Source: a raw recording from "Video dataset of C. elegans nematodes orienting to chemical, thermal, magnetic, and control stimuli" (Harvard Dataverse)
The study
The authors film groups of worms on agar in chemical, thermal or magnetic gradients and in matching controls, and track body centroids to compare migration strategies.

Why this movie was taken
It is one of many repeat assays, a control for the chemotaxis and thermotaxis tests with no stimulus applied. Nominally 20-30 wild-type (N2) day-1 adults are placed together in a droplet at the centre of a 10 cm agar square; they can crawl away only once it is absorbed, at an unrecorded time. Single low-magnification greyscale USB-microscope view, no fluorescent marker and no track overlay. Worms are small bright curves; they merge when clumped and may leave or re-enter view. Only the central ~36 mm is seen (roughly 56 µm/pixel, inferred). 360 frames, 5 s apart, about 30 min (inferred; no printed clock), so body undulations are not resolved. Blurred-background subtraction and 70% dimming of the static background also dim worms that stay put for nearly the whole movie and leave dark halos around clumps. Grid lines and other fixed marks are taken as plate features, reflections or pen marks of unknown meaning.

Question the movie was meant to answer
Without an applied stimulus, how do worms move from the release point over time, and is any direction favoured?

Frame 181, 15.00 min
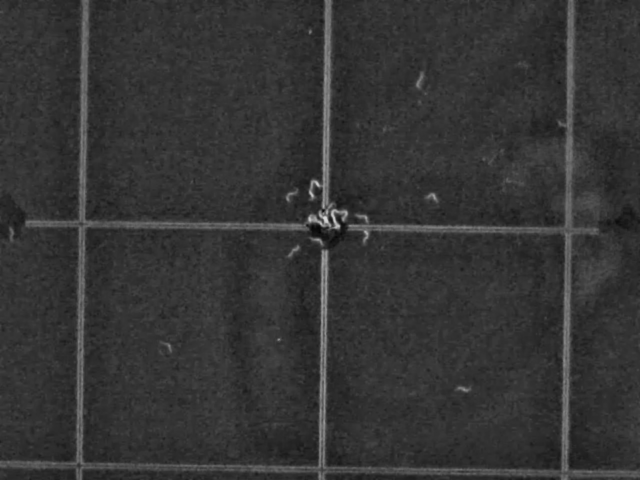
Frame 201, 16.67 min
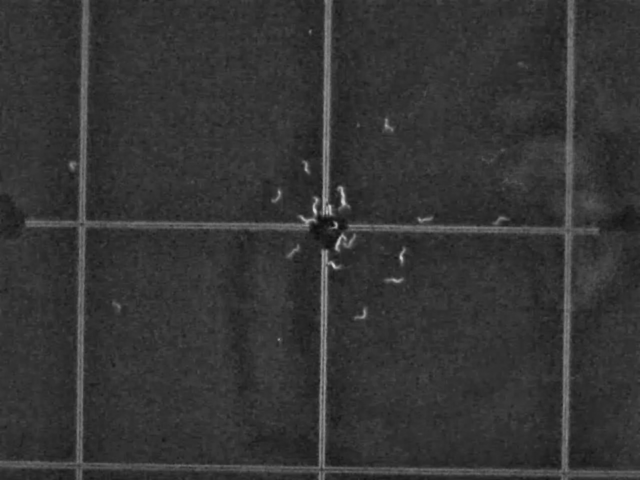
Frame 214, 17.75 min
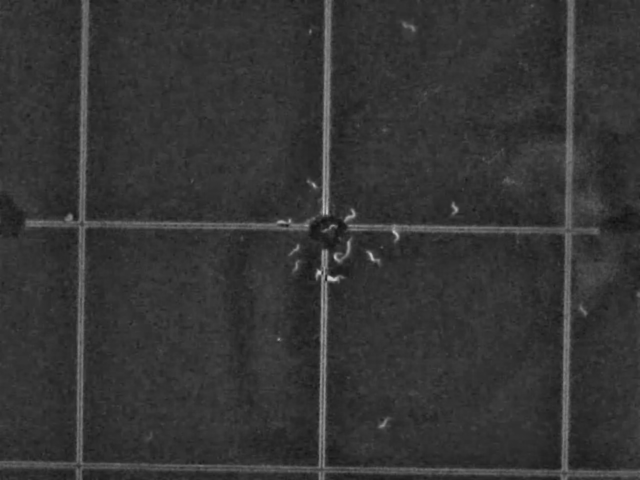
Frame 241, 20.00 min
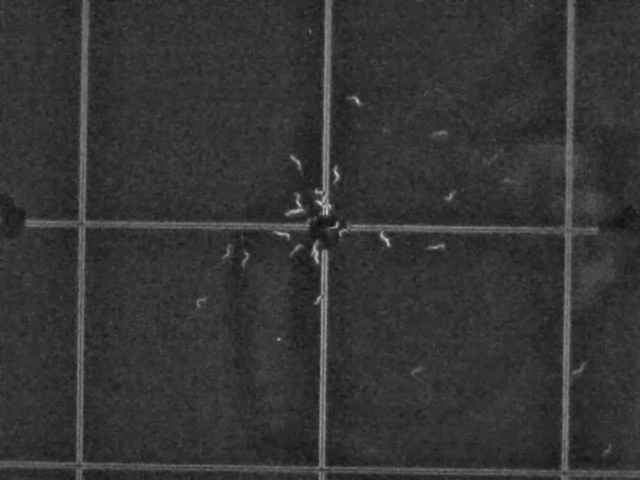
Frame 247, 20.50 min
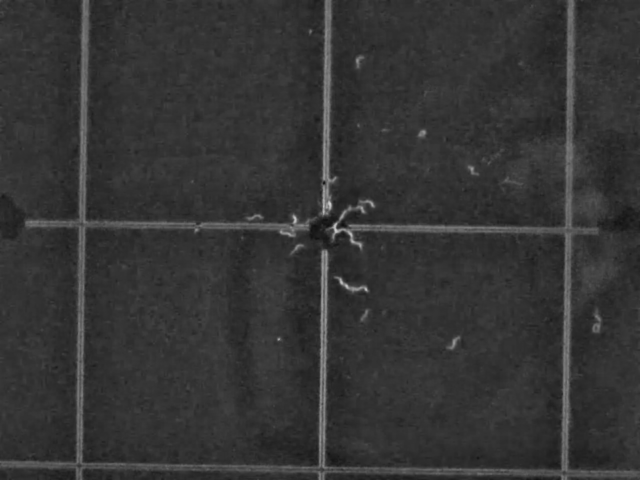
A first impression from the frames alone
The crowd at the release point opens and re-forms repeatedly. Seen: bodies separate near 12.5, 13.75, 16.67 and 22 min. Tangles or dense rings are back near 13.17, 15.00, 21.67, 23.6 and 25.5 min, and about 20 bodies remain in view to the end. Worms that separate freely are not trapped in a drop. Inference: looping returns may suffice, but near-simultaneous arrivals could also reflect droplet residue, a moist patch, secreted attractants or contact-induced slowing.

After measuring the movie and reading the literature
Worms linger and mill around their release spot
In this one control movie roughly 14 of about 20-25 worms in view stayed within 4 mm of where they were put down for most of half an hour, shuffling in and out one by one; no collective opening and closing was detected, and what keeps them there is untested.

What can be said first is what failed. Simulated worms that walk without any sense of direction do not keep the crowd together: the count near the spot drains from about 14 to 4 in fifteen minutes, while the real one holds. Some local hold is therefore likely, although the same simulation underpredicts in three other movies and treats jitter in the clump as movement. Its cause is untested: contact, moisture, local search and weak attraction cannot be separated here, since no single-worm or empty-droplet control exists.

What is seen: in this movie 13-15 worm-equivalents remain within 3.8 mm of the release spot from 9 to 27 minutes, then 8.6. Meanwhile the largest clump shrinks from seven worms to two. Worms crawl freely, and ten unbroken tracks go out and come back, against 32 that did not return or were lost.

The repeated opening and re-forming is not supported as an event of the crowd. Worms near the spot do not move outward or inward together: their steps are uncorrelated, in a test that detected an added common motion. The named open and closed moments overlap in number of separate bodies. Fluctuations within 40 px match independent walkers; those within 70 px are larger than simulated, perhaps from counting noise. A weak 4-minute peak in three related measures does not survive correction. My earlier sub-Poisson argument was unsound and is withdrawn.

From about 5 mm outward, worms in this movie come back about as often as undirected walkers at 100 and 130 px, more often at 160 px. That agreement does not extend to LINCTX_3, where almost none return. Closer in, sharp turns were commoner when heading outward (89/243 against 31/144), strengthening with time, and inner returns exceeded simulation, 21 of 51. Among well-separated worms the difference keeps its direction but loses significance, and four of four other movies lack it. A weak short-range pull is neither shown nor excluded.

Some worms remain centrally in five of five other movies, but only LINCTRL_4 clearly shows the open milling form. The nearest paper opened, PMC4358340, describes local search by single worms off food; PMC3818405 shows that random-walk models are imperfect for this animal. The dataset record does not mention the behaviour, and the preprint could not be read. What is left as new is small: a description of a loosely milling crowd. I regard it as ordinary lingering after release.

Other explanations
1. Short-range attraction to the spot or crowd (about 15%). For: at 40-100 px, large turns are commoner heading outward (89/243) than inward (31/144), bootstrap difference 0.04-0.25; eight placebo centres -0.14 to 0.06; the excess grows through the movie, 0.05, 0.12, 0.23; inner returns 21 of 51. Against: with neighbours over 20 px away 47/154 against 19/89, p=0.14; over 30 px 25/80 against 10/42, p=0.53. The direction persists, so this is loss of significance in a smaller sample, not proof of absence. Absent in 4 of 4 other movies.
2. Contact: slowing, reversal or adhesion (about 40% as main cause of the hold). For: the bias is clearest where crowded detections are included. Against: no direct test; tracking swaps would look the same.
3. Moist or residue patch (about 25% as contributor). For: density stays centred on the spot. Against: no moisture visible; needs an empty-droplet control.
4. Off-food local search (about 40% as contributor). For: known in single worms; occupancy drops after 27 min. Against: individuals cannot be followed through the crowd.
5. Collective or rhythmic regrouping (about 5%). For: three related measures share a 4.2 min peak, best uncorrected p about 0.05. Against: no shared radial motion.

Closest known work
Nearest opened: PMC4358340 (passages). After removal from food, single worms turn often and stay near their start for about 15 min, then range widely. Same: lingering near the start, later leaving. Differs: individuals, no clump; here the decline comes after 27 min of a group recording whose release time is unknown. Left as new: only the description of a loosely milling release crowd in one movie, clearly similar in one other.
PMC3818405 (opened in part): single N2 off food have locally convoluted paths, yet 28-29% are more directional than a correlated random walk predicts. Differs: no group, no return analysis in the parts read. It also warns that random-walk models are imperfect here.
PMC5543152 (opened, passages): ascarosides repel adult hermaphrodites, weak evidence against a simple pheromone lure.
PMC12310198 (not opened, abstract): stochastic account of declining reorientation off food.
PMC13252393 (not opened, abstract): dense groups near food prefer local worm density.

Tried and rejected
- My first argument that the count varies less than Poisson is withdrawn: slow trends had been removed and steady occupancy is not a Poisson process. Replaced by independent-walker and collective-motion tests.
- Turn bias as proof of attraction: not significant for isolated worms.
- Steering towards the centre: -3.8 to 6.0 degrees per step in this movie, no stronger near than far. Positive values of 15-31 degrees at 50-70 px or closer appear in LINCTRL_9, LINCTX_3 and LINTTX_5, small samples near the clump, not pursued.
- Rhythm in other movies: some uncorrected hits (LINTTX_5 largest clump 5.7 min, p<0.001; LINCTX_3 count within 70 px 8.5 min, p=0.002), at different periods; not pursued.
- LINCTRL_4 early area counts: background drift; its tracks were not used.

Could processing produce it? Median subtraction dims still worms and grid lines hide parts of others; overlap makes a loosening clump gain area, so a rise in area is not evidence of return. The tangles and free bodies are in the unsubtracted single frames. Selecting moments from a continuously varying crowd could by itself give the 'open' and 'closed' impression.

